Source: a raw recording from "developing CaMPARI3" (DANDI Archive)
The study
CaMPARI is a fluorescent calcium sensor that violet light converts permanently from green to red while calcium is high. It also dims reversibly when it binds calcium, the opposite sign to GCaMP. To develop CaMPARI3, CaMPARI1 and candidate variants were expressed in mice with viral vectors and compared by two-photon imaging of living visual cortex.

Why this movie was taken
It is one of many recordings in that comparison. Mouse phpV7-6 (P60) expresses variant 7 after retro-orbital injection of a PHP.N-capsid virus; 140 µm deep, 950 nm, during visual stimulation of unrecorded type and timing. Left: fluorescence. Right: same area, fall below each pixel's 85th percentile in this clip, in noise units (1 black, 10 white), so dimming looks white. Raw frames 710-2509 of 9640 at 30 Hz, 12 averaged per frame: 150 frames, 0.4 s apart, 0-59.6 s. Crop 172x172 of 512x512 pixels, enlarged 2-fold; crop and excerpt were selected using the authors' traces, so are not a random sample. Smoothed; motion and bleaching uncorrected. Flickering mottle is noise; movement, bleaching, stray light or vessel shadows can also show. No scale; orientation uncertain.

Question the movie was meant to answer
Does variant 7 fluorescence change locally during visual stimulation, and if so where, when and for how long?

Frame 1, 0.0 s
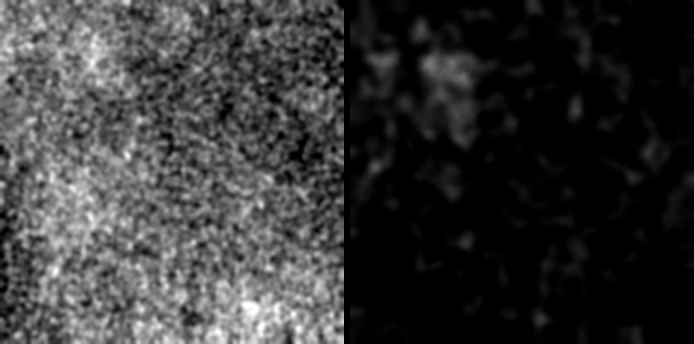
The system is the upper cortex of a living mouse, where variant 7, delivered through the blood by a virus, fills neurons and the mesh of dendrites and axons between them (neuropil). A depth of 140 µm probably corresponds to the top of layer 2/3. When a visual stimulus drives these neurons to spike, calcium enters through voltage-gated channels and, at synapses, through NMDA receptors; pumps and exchangers then clear it. In CaMPARI sensors, calcium-loaded calmodulin grips its partner peptide and alters the nearby chromophore, so an active cell dims, then brightens again as calcium falls. The recording asks whether variant 7 reports visual activity this way, independently of its permanent photoconversion.

At the start, the tissue gives diffuse, grainy fluorescence in which I cannot outline cell bodies with confidence, so much of the signal probably comes from neuropil. Most of the field sits near its own upper fluorescence level, consistent with low calcium. One compact patch with a tapering extension, overlapping a brighter, soma-sized structure, is modestly dimmer than its reference level. This could be a neuron or local neuropil already holding raised calcium, or the tail of an earlier response, but a single frame cannot exclude movement, a vessel shadow or noise. Whether it deepens or recovers will be the test.

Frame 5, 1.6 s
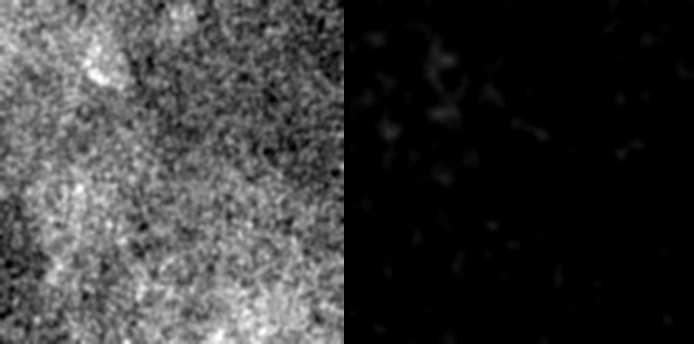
The dimmed patch is recovering, as expected if a neuron that had been active was clearing its calcium and letting variant 7 return to its bright, calcium-free state. The signal fades over about 1.6 s without deepening first, and the same place now holds a compact, bright, soma-sized body. The body gains about 4% of its raw signal while the field as a whole gains about 1%, so most of its recovery is its own. The lower extension fades too, and only weak fragments remain around the body.

Calcium pumps and exchangers probably lower calcium over hundreds of milliseconds, while slow release of calcium from the sensor could stretch the optical recovery; in other work, the original CaMPARI unbinds calcium slowly (PMC6202339). The onset came before this clip, so I cannot link it to a stimulus. A slow shift in focus could also brighten and sharpen the body. Scattered specks elsewhere weaken partly because the whole field brightens slightly and partly because smoothing leaves more noise at the clip's start.

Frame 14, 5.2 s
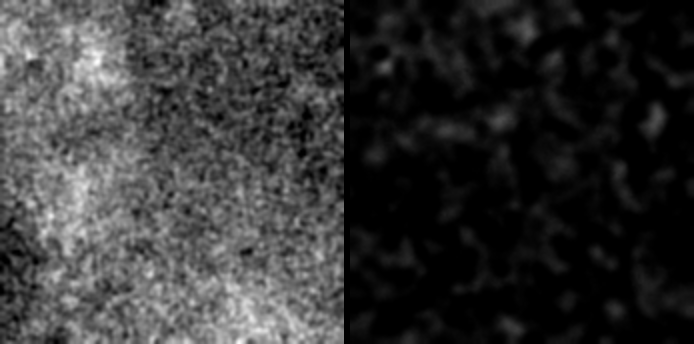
Dimming is now starting weakly across much of the tissue, as would happen if many axons and dendrites took up calcium together and their variant 7 went dark. Until about 3.2 s nearly everything stayed near its upper level, and the bright soma-sized body remained distinct, so its recovery was complete. Scattered dimming then appeared by 4.0 s and strengthened through 5.2 s, including a band just below the body and patches away from it. A visual stimulus could recruit neuropil this broadly, but its timing is unknown and no single cell stands out.

Sideways movement explains little of this, because the labelled outlines stay in place to within about a tenth of the body's width. The body loses contrast as it dims, by about as much in raw signal as the rest of the field, so a small change of focus remains possible but is not shown. Vessel dilation could contribute by absorbing light, especially if the band follows a vessel; bleaching alone should be more gradual.

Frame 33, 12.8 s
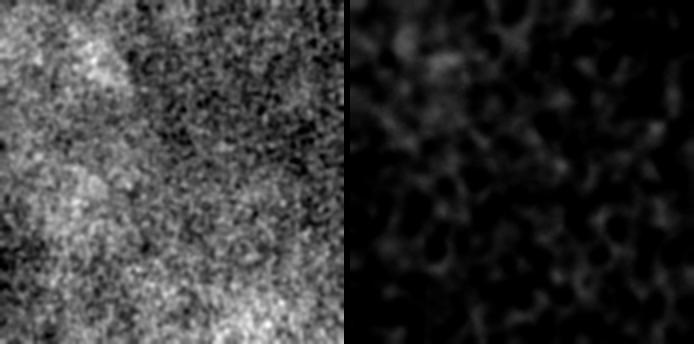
Fluorescence across the tissue recovered and then fell again, as if neuropil calcium had cleared and a second broad wave of activity had begun. The dimming that was starting at 5.2 s did not build: it weakened by 6.4 s and was nearly gone from 7.6 to 8.8 s, when the soma-sized body was distinct again. This reversal argues against bleaching. Weak dimming returned by 10.4 s and was stronger at 11.6 s, mainly around that body and its neighbouring neuropil, with patches trailing away from it. By 12.8 s it was more diffuse and the patches had rearranged.

Two episodes several seconds apart could follow repeated visual stimuli, but the stimulus timing is unknown. By 12.0 s the body has lost nearly three times as much raw signal as the field average, so the cell could be adding a response of its own. Brightness changes also stand out most where sensor is abundant, however, so this concentration need not mean that the cell fired. The thin neurite-like process beside it keeps its place and contrast within the noise, so movement has no direct support here, although a change of focus confined to the body cannot be excluded.

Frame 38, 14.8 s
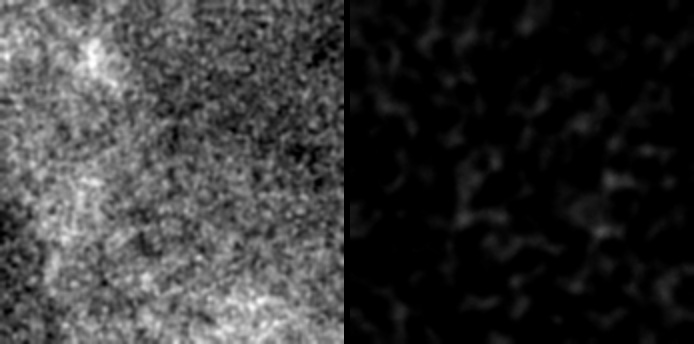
The neuropil is returning to its bright, low-calcium state, so the second broad dimming is ending much as the first did. Variant 7 brightens first across the tissue around the soma-sized body, where patches still present at 12.8 s thin through 13.6 s and are nearly gone by 14.4 s. The body is compact again by 14.8 s. If calcium caused the dimming, its clearance and slow release from the sensor would give this gradual return without a sharp end. Both episodes lasted roughly 4 s and began about 6 s apart, which would suit repeated stimulation, though two events cannot establish a rhythm.

A refocusing plane could also restore the body's contrast as its surroundings brighten, but no labelled outline moves measurably, and the nearby neurite-like process shows no change in contrast above the noise. Blood volume returning to its earlier level would also brighten the field together. The faint patches left elsewhere barely exceed the noise, and I would not call them responses.

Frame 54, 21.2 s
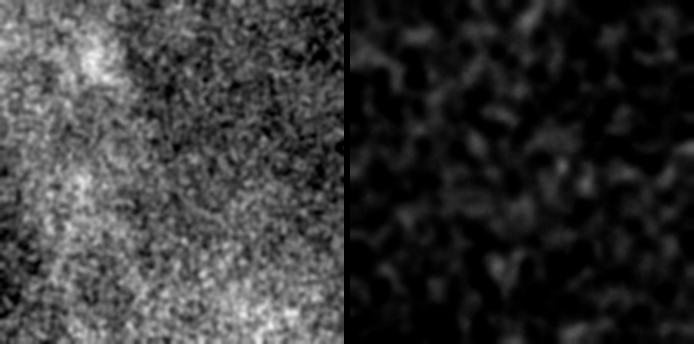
The tissue dims twice more, as if neuropil calcium rose and cleared together across the whole area, but no cell or patch clearly responds on its own. Variant 7 regained its upper level by 16.0 s, dimmed weakly everywhere by 16.8 s, stayed dim at 18.0 s, and was bright again at 19.2 and 20.0 s. By 21.2 s it has dimmed once more, somewhat more strongly. The 16.8 s onset fits the roughly 6 s spacing I suggested, but the next dip comes only about 4 s later, which weakens the case for regular stimulation.

Unlike the second episode, neither dip centres on the soma-sized body, though it takes part, losing about twice as much raw signal as the field average. Sparsely labelled tissue takes part too. Synchronous neuropil activity could do this, but so could a shared cause such as blood-volume change: in mouse visual cortex, gratings lower the apparent fluorescence even of calcium-insensitive GFP (PMC12119086). The body's smaller look at 18.0 s accompanies its own dimming and need not mean that focus changed.

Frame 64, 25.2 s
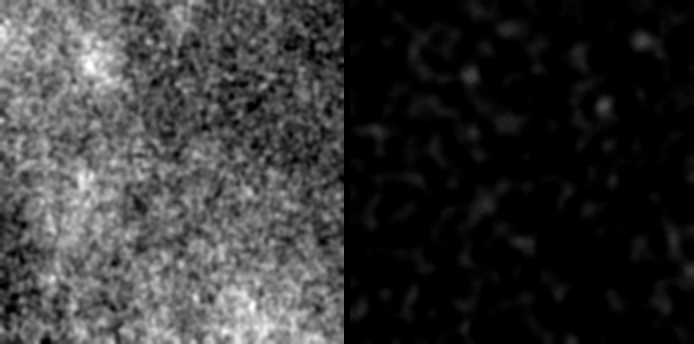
The broad dimming deepened until about 22.0 to 22.4 s and then reversed, as if neuropil calcium rose over roughly a second and cleared more slowly. Variant 7 is bright again almost everywhere by 25.2 s, so the episode lasted about 4 s, like the first two.

Two compact sites now look dimmer than their surroundings. One is a short, elongated labelled structure at the margin of the sparsely labelled tissue, faint at 21.2 s, strongest at 22.4 s and weaker by 23.2 s. The structure was already there before the dip, at 19.2 to 20.4 s, and brightens again from 24.0 s, so a dendrite or small cell may have filled with calcium and cleared it. The other site, far from it, follows nearly the same course without an obvious labelled structure beneath it.

Both follow the field's own time course, and neither falls further than chance variation allows once the shared dip is removed, so they are weak candidates. Recovery is uneven: weak dimming lingers near the soma-sized body at 24.4 s after deeper-labelled neuropil elsewhere has brightened.

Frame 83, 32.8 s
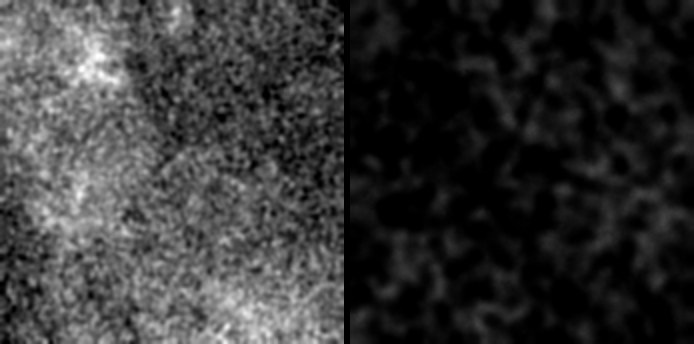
The tissue returns to its brightest, lowest-calcium-like state and then begins another shallow dimming, still without one cell clearly responding. Weak dimming at 27.6 s, mainly in neuropil on the soma-sized body's side, gives way by 28.8 s to faint patches in the tissue farther away. By 30.4 s variant 7 is at its upper level almost everywhere, so bleaching is not dominating. Dimming then returns in scattered neuropil at 31.6 s and is broader at 32.8 s. The body and the neuropil beside it fall at least as far as the rest in raw signal, but they start from an unusually bright peak, so they barely drop below their reference level.

Such a shared fall suits synchronous neuropil calcium or a change in blood volume better than recruitment of separate patches. The body's hooked outline at 30.4 s resembles the one at 2.0 s, as a rim of cytoplasm around a sensor-poor nucleus would look, so "soma-sized body" is probably one cell cut through its rim, although overlapping processes are not excluded. Its outline varies no more than the noise allows, which gives no support for movement.

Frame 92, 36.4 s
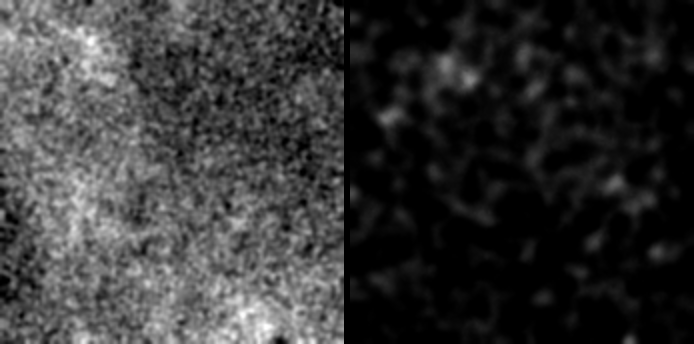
The tissue partly recovers from one shallow dimming and begins another that now centres on the soma-sized body, as would happen if this cell and adjacent neuropil took up calcium. Variant 7 brightens first on the body's side by 33.6 s, then farther away, but at 35.2 s the field has regained only part of the brightness it had at 30.4 s. The body starts to fall relative to the field at about 35.6 s; dimming is plain by 36.0 s and strengthens over the next 0.4 s, strongest on the body and in a small patch beside it. A separate compact site in sparsely labelled tissue dims at 33.6 to 34.0 s and again at 36.4 s. It could be a repeatedly active process, though its fall is not clearly larger than that of its surroundings.

A sideways shift does not explain the new dimming, because the labelled outlines stay in place to within about a tenth of the body's width. A change of focus is still possible, but the other labelled structures are at their sharpest as the body begins to dim.

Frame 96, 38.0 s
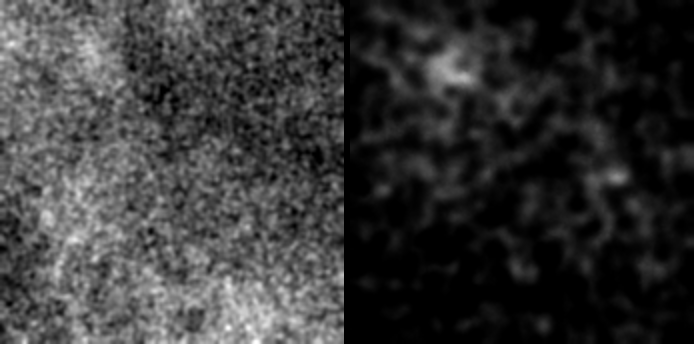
The soma-sized body and its immediate surroundings go on dimming, as expected if calcium kept accumulating in one cell or a local knot of neuropil. This is the clearest local candidate so far: two separate spots at 36.4 s merge into one soma-sized patch by 37.2 s, which persists and strengthens to 38.0 s. Since 35.2 s the body has lost about six times as much raw signal as the field average. A ramp of about 2 s since 36.0 s would suit sustained firing read out by a slow sensor better than a single brief burst. Neighbouring neuropil joins in weakly by 38.0 s, whereas the well-labelled neuropil at the far edge stays near its upper level, so a uniform fall in brightness cannot explain it. The small side patch fades, but a distant compact site stays dim.

The body fades without moving sideways, so a displaced border is a poor explanation. A local change of depth or a vessel shadow remains a rival, because no calcium-insensitive signal was recorded. Recovery in place would favour calcium but could not prove it.

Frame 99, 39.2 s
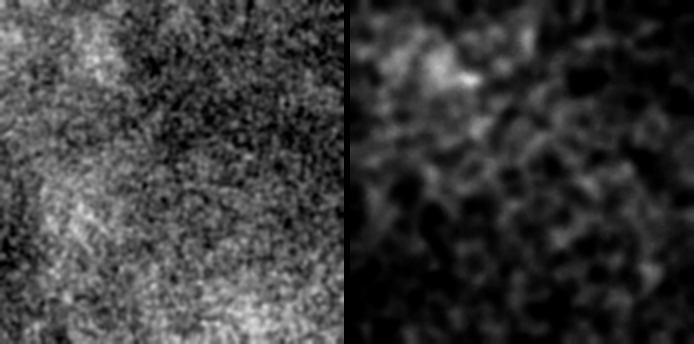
The local dimming reaches a plateau as weaker dimming spreads through the neuropil, as would happen if one calcium-loaded cell stayed active while surrounding axons and dendrites joined in. Variant 7 falls most at a compact spot on the flank of the soma-sized body; this spot sharpens by 38.4 s, holds at 38.8 s and eases slightly by 39.2 s. The broader patch beside it, on the body itself, persists, so the site has been dim for about 3 s, which suits sustained activity or a slow sensor. The field meanwhile reaches its lowest level so far, while the body's extra dimming below it no longer grows. The compact site in sparsely labelled tissue eases slightly and blends into the spreading dimming.

The flank borders sparsely labelled tissue, where a displaced edge would also look dark, but a sideways shift as large as a tenth of the body's width would account for only about a quarter of the fall there, and for almost none of the fall on the body. A change of depth remains possible. Recovery has barely begun, so that test remains open.

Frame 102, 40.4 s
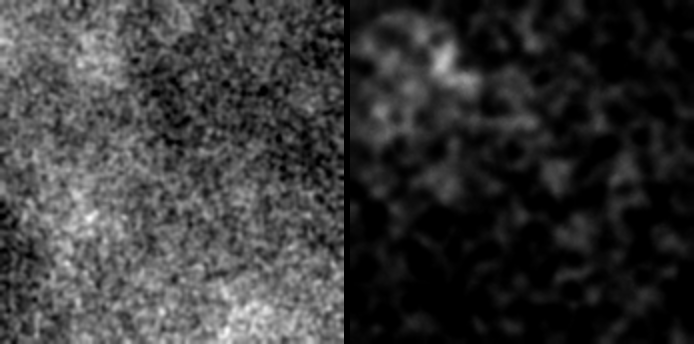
The neuropil partly clears its shallow dimming while the soma-sized body stays dim, as would happen if axons and dendrites farther away cleared their calcium but a single cell held its own. Variant 7 brightens across much of the tissue between 39.6 and 40.4 s, although the neuropil on the body's side remains dim. The body has now been dim for more than 4 s, while the field has begun to brighten, so a tissue-wide fall cannot account for it. Continued firing or slow release of calcium from the sensor could sustain it.

The site is also changing shape. The compact flank spot fades, the broad patch narrows, and by 40.4 s the deepest dimming has returned to the part of the body that is normally brightest, joined to the old spot in a bend. That bend follows the body's own hooked outline, as dimming of a cell's cytoplasmic rim would. A labelled border pushed sideways should instead leave a brighter edge on one side, and none appears. Other labelled structures lose a little contrast at about 39 to 40.4 s, so a change of focus could contribute, but much less than the body's own loss.

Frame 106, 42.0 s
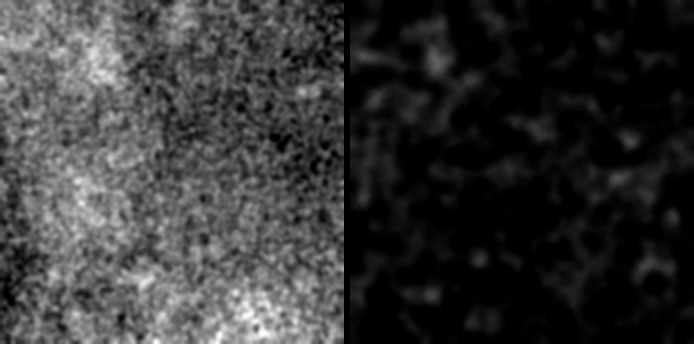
The local site is now recovering, as expected if the cell cleared its calcium and variant 7 shed its own. Dimming stays strong at 40.8 s, separates into two adjoining spots by 41.2 s and falls sharply only between 41.6 and 42.0 s, leaving a weak remnant on the soma-sized body, which is compact and bright again. The whole episode lasted about 6 s, the longest so far.

Surrounding neuropil brightens at the same time, but the body regains about three times as much raw signal as the field average, so most of its return is its own. It also recovers faster than it dimmed, which slow sensor kinetics alone explain poorly; an abrupt end to sustained firing, or a plane coming back into focus, would suit it better. The recovery test is met in the sense that the body returned in place, with its outline unshifted, but a reversible change of depth would pass it too. A narrow, straight dim strip at 41.2 to 41.6 s could be a dendrite, a capillary shadow or noise.

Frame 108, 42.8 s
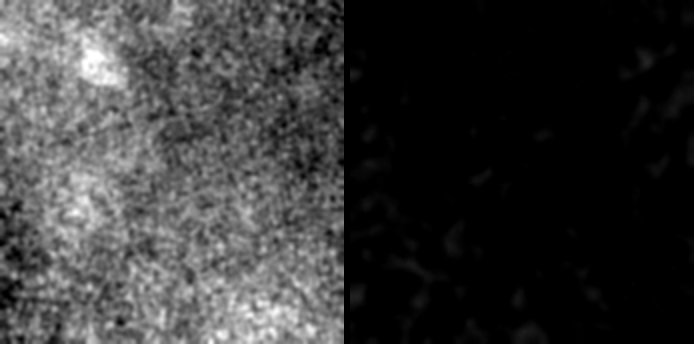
The tissue completes its recovery, as would happen if the soma-sized body and the surrounding neuropil had all cleared their calcium, leaving variant 7 in its bright state. Most of the remaining dimming disappears by 42.4 s. The remnant on the body is gone by 42.8 s, when only faint scraps persist, mainly in sparsely labelled tissue and at the field's margins, too weak to call responses. The long local episode therefore ended in place, with no lasting loss of fluorescence there, which argues against bleaching.

The body keeps brightening and by 42.8 s stands above the level it held just before the episode, with a sharp oblique outline and a bright core. The whole field is near a peak at the same moment, so part of this overshoot is shared and cannot be read as unusually low calcium in this cell. Calcium clearance, reduced blood volume or better focus could each add to it. The outline is the one seen earlier, returned in the same place, so nothing here requires the tissue to have shifted.

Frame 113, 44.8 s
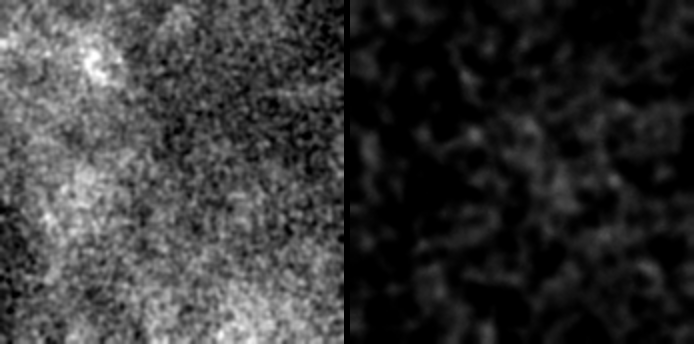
The tissue is starting another shallow dimming, as would happen if axons and dendrites took up calcium together. Variant 7 remains near its upper level until 43.2 s, falls in scattered patches from 43.6 s, and is lower across much of the tissue by 44.8 s. No patch stands out as a single responding cell. The dimming shows mainly away from the soma-sized body, but the body is falling too, by more raw signal than the field average. It has come down from an unusually bright peak and so does not yet sit far below its reference level; it cannot be called quiet.

A fall shared by well-labelled and sparsely labelled tissue suits broad neuropil activity, a change in blood volume or a drop in stray light, though the build-up over about 1.2 s suits a switched light poorly. The body's outline shrinks to a narrow core by 44.8 s as it loses brightness, with no measurable sideways shift. A faint ring in sparsely labelled tissue at 43.6 to 44.0 s, possibly a soma with a sensor-poor nucleus, is too close to the noise to show a change of focus.

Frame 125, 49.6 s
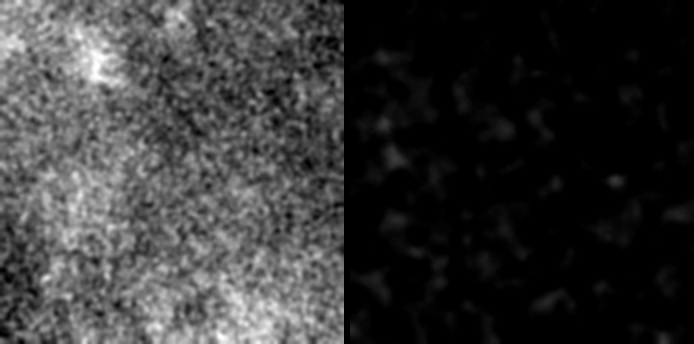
The neuropil deepens its dimming and then recovers, as would happen if calcium rose in many axons and dendrites over about 2 s and cleared more slowly. Variant 7 is lowest around 45.6 to 46.4 s, eases into scattered, shifting patches by 47.2 to 48.0 s, and is near its upper level almost everywhere by 49.6 s. The episode lasted about 5 s. The soma-sized body shows little dimming below its reference level, yet it follows the same course, staying below its 43.2 s peak and brightening again with the field.

One site stands out modestly in the sparsely labelled tissue: a small spot gains a tapering extension at 45.6 s, broadens by 46.4 s and breaks up by 47.2 s. It lies where a compact site dimmed at 33.6 s and from 36.4 to 38.0 s, so a dendrite or small cell could be active repeatedly, but its fall is no larger than chance allows once the shared dip is removed. A faint spot reappears there at 48.8 to 49.6 s, barely above the noise, and I would not call it a second response.

No sideways movement is evident, and a vessel shadow or blood-volume change could still contribute.

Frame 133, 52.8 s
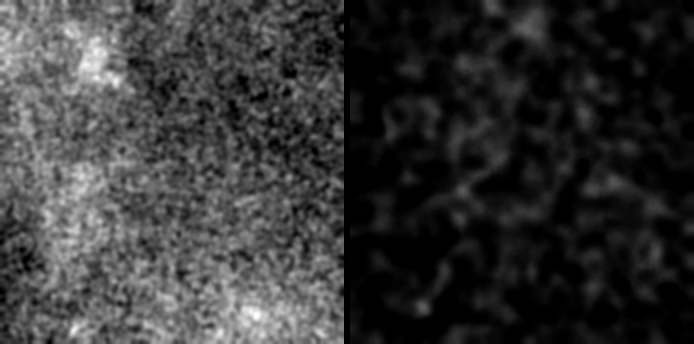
The neuropil stays near its bright, low-calcium state until about 51.6 s, then begins another shallow dimming, as would happen if many axons and dendrites took up calcium together. Variant 7 shows only weak, shifting patches at first, but by 52.4 s it has dimmed across much of the sparsely labelled tissue, and slightly more by 52.8 s. The soma-sized body stands out little against its reference level, but it too has lost brightness since 50.0 s, by somewhat more than the field average. The preceding episode began about 8 s earlier, so the spacing still looks irregular.

Some of the dimming follows thin, oblique lines present at both 52.4 and 52.8 s. These could be active dendrites, but capillary shadows would look similar, and smoothing links neighbouring moments so strongly that two in a row are hardly independent. No labelled outline shifts measurably, so a shared change in calcium or blood volume explains the broad dimming at least as well as focus does.

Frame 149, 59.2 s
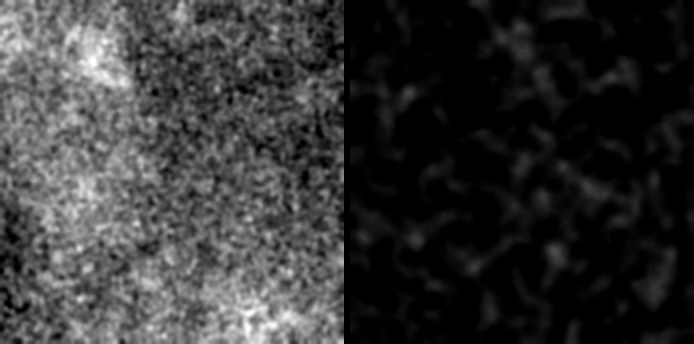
The tissue completes one shallow dimming and passes through a weaker one, as if calcium in many axons and dendrites rose and cleared twice. Variant 7 is dimmest in the sparsely labelled neuropil at about 54.0 to 54.8 s and recovers by 56.0 s, first in the better-labelled neuropil, so the episode lasts about 4 s. Faint, broad dimming returns at 57.2 to 58.0 s and has mostly cleared by 59.2 s.

A small spot in the sparse tissue stands out at 54.0 s and remains nearby, weaker, through 56.0 s. A local process could do this, but it barely exceeds its surroundings. The oblique lines at 52.8 s are gone by 54.0 s, which weakens my suggestion of active dendrites.

The soma-sized body dims with the first dip, reaching its lowest point near 55.2 s, slightly after the field, and returns with it; its response is shallow and does not stand out from the shared fall. The 36 to 42 s episode therefore remains the strongest local candidate whose onset is in view, unproven as calcium or as visually driven, and the near-complete final recovery again argues against dominant bleaching.

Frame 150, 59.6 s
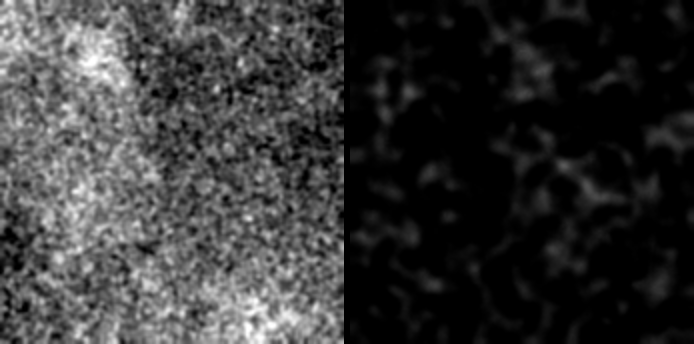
The tissue stays near its bright, low-calcium state as the clip ends, with no new response. Variant 7 shows only faint scraps of dimming, mainly in sparsely labelled tissue, and their rearrangement since 59.2 s is no larger than the flicker between neighbouring frames. The soma-sized body remains bright and undimmed.

For the question asked, variant 7 fluorescence does fall locally: the soma-sized body dims from about 36 to 42 s and recovers in place, and the same body was already dim when the clip opened. Shallower dips lasting about 2 to 5 s recur across the neuropil at irregular intervals. Calcium entry could explain both. Blood-volume changes could explain the shared dips, since in mouse visual cortex gratings also lower the fluorescence of calcium-insensitive GFP (PMC12119086), and a change of depth could add to the local one. Sideways movement is too small to explain it. Without stimulus times or a calcium-insensitive reference, none of the dips can be assigned to vision. The return to near the upper level shows that they were reversible, as sensor dimming should be, but blood volume and focus are reversible too.

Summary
In living visual cortex, virally delivered variant 7 fills neurons and neuropil. When neurons fire, calcium entry should make calmodulin grip its partner peptide and dim the sensor; clearance should brighten it again.

One site, a bright, crescent-shaped, soma-sized body, probably a cell's rim around its nucleus, opened modestly dim and was recovering by 1.6 s. It dimmed again within a broader episode (10.4 to 14.8 s). Its strongest dimming began near 36.0 s, formed one patch by 37.2 s, was deepest on one flank at 38.4 to 39.2 s and on the body's brightest part by 40.4 s, and mostly recovered by 42.0 s.

Shallow dips lasting about 2 to 5 s recurred irregularly across the field, including from about 4.0, 16.8, 20.8, 27.2, 31.6, 43.6, 52.0 and 57.2 s. The body fell with most of them, even when it hardly dropped below its reference level. Near-complete recovery argues against dominant bleaching. Labelled outlines kept their place to within about a tenth of the body's width.

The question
Partly. Variant 7 fluorescence changes locally: the body is dim at 0.0 s and most clearly from 36.0 to 42.0 s, for about 6 s. The 38.0 s frame shows this as a strong patch over a faded body; by 44.8 s the body is bright again and the patch gone. Weaker, broader dimming is shown at 21.2 s. A smaller site in sparsely labelled tissue is dim at 38.0 s, but does not clearly exceed the shared dip.

The movie does not show that vision or calcium caused these changes. Stimulus times are missing. In a related published study of CaMPARI sensors, gratings in 8 directions lasted 4 s, separated by 4 or 8 s of grey (PMC9871923), and in one companion recording of another variant a cell dims about every 8 s. This clip shows no clear 8 s cycle. Blood-volume changes could imitate the shared dips, and a change of depth the local one. The crop was chosen using activity traces, so it cannot show how common responses are.

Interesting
1. The body dims most strongly at 0.0 and 38.0 s, and less certainly at 11.6 s. The 36 to 42 s loss follows the body's own crescent outline, with no brighter edge beside it, so one cell dimming fits better than a border pushed sideways. I am fairly sure of the local loss, less sure of its cause. Co-expressing a calcium-insensitive red protein and imaging several depths would separate calcium from focus.

2. The body stays dim while the shared dimming eases, from about 39.6 to 41.6 s, then regains about three times as much signal as the field within about 1.5 s. Sustained firing that stopped abruptly could explain this, and a direction-selective cell might answer only one of several gratings, but that is a guess. My confidence in calcium is moderate. Logged stimulus times, or a fast red calcium indicator in the same cell, would test it.

3. The field dips together in well-labelled and sparsely labelled tissue. Synchronous neuropil activity could do this, but gratings lower even GFP fluorescence in mouse visual cortex through blood-vessel changes (PMC12119086). My confidence in calcium is low. Labelled vessels and a GFP control mouse under the same stimulus would test this.

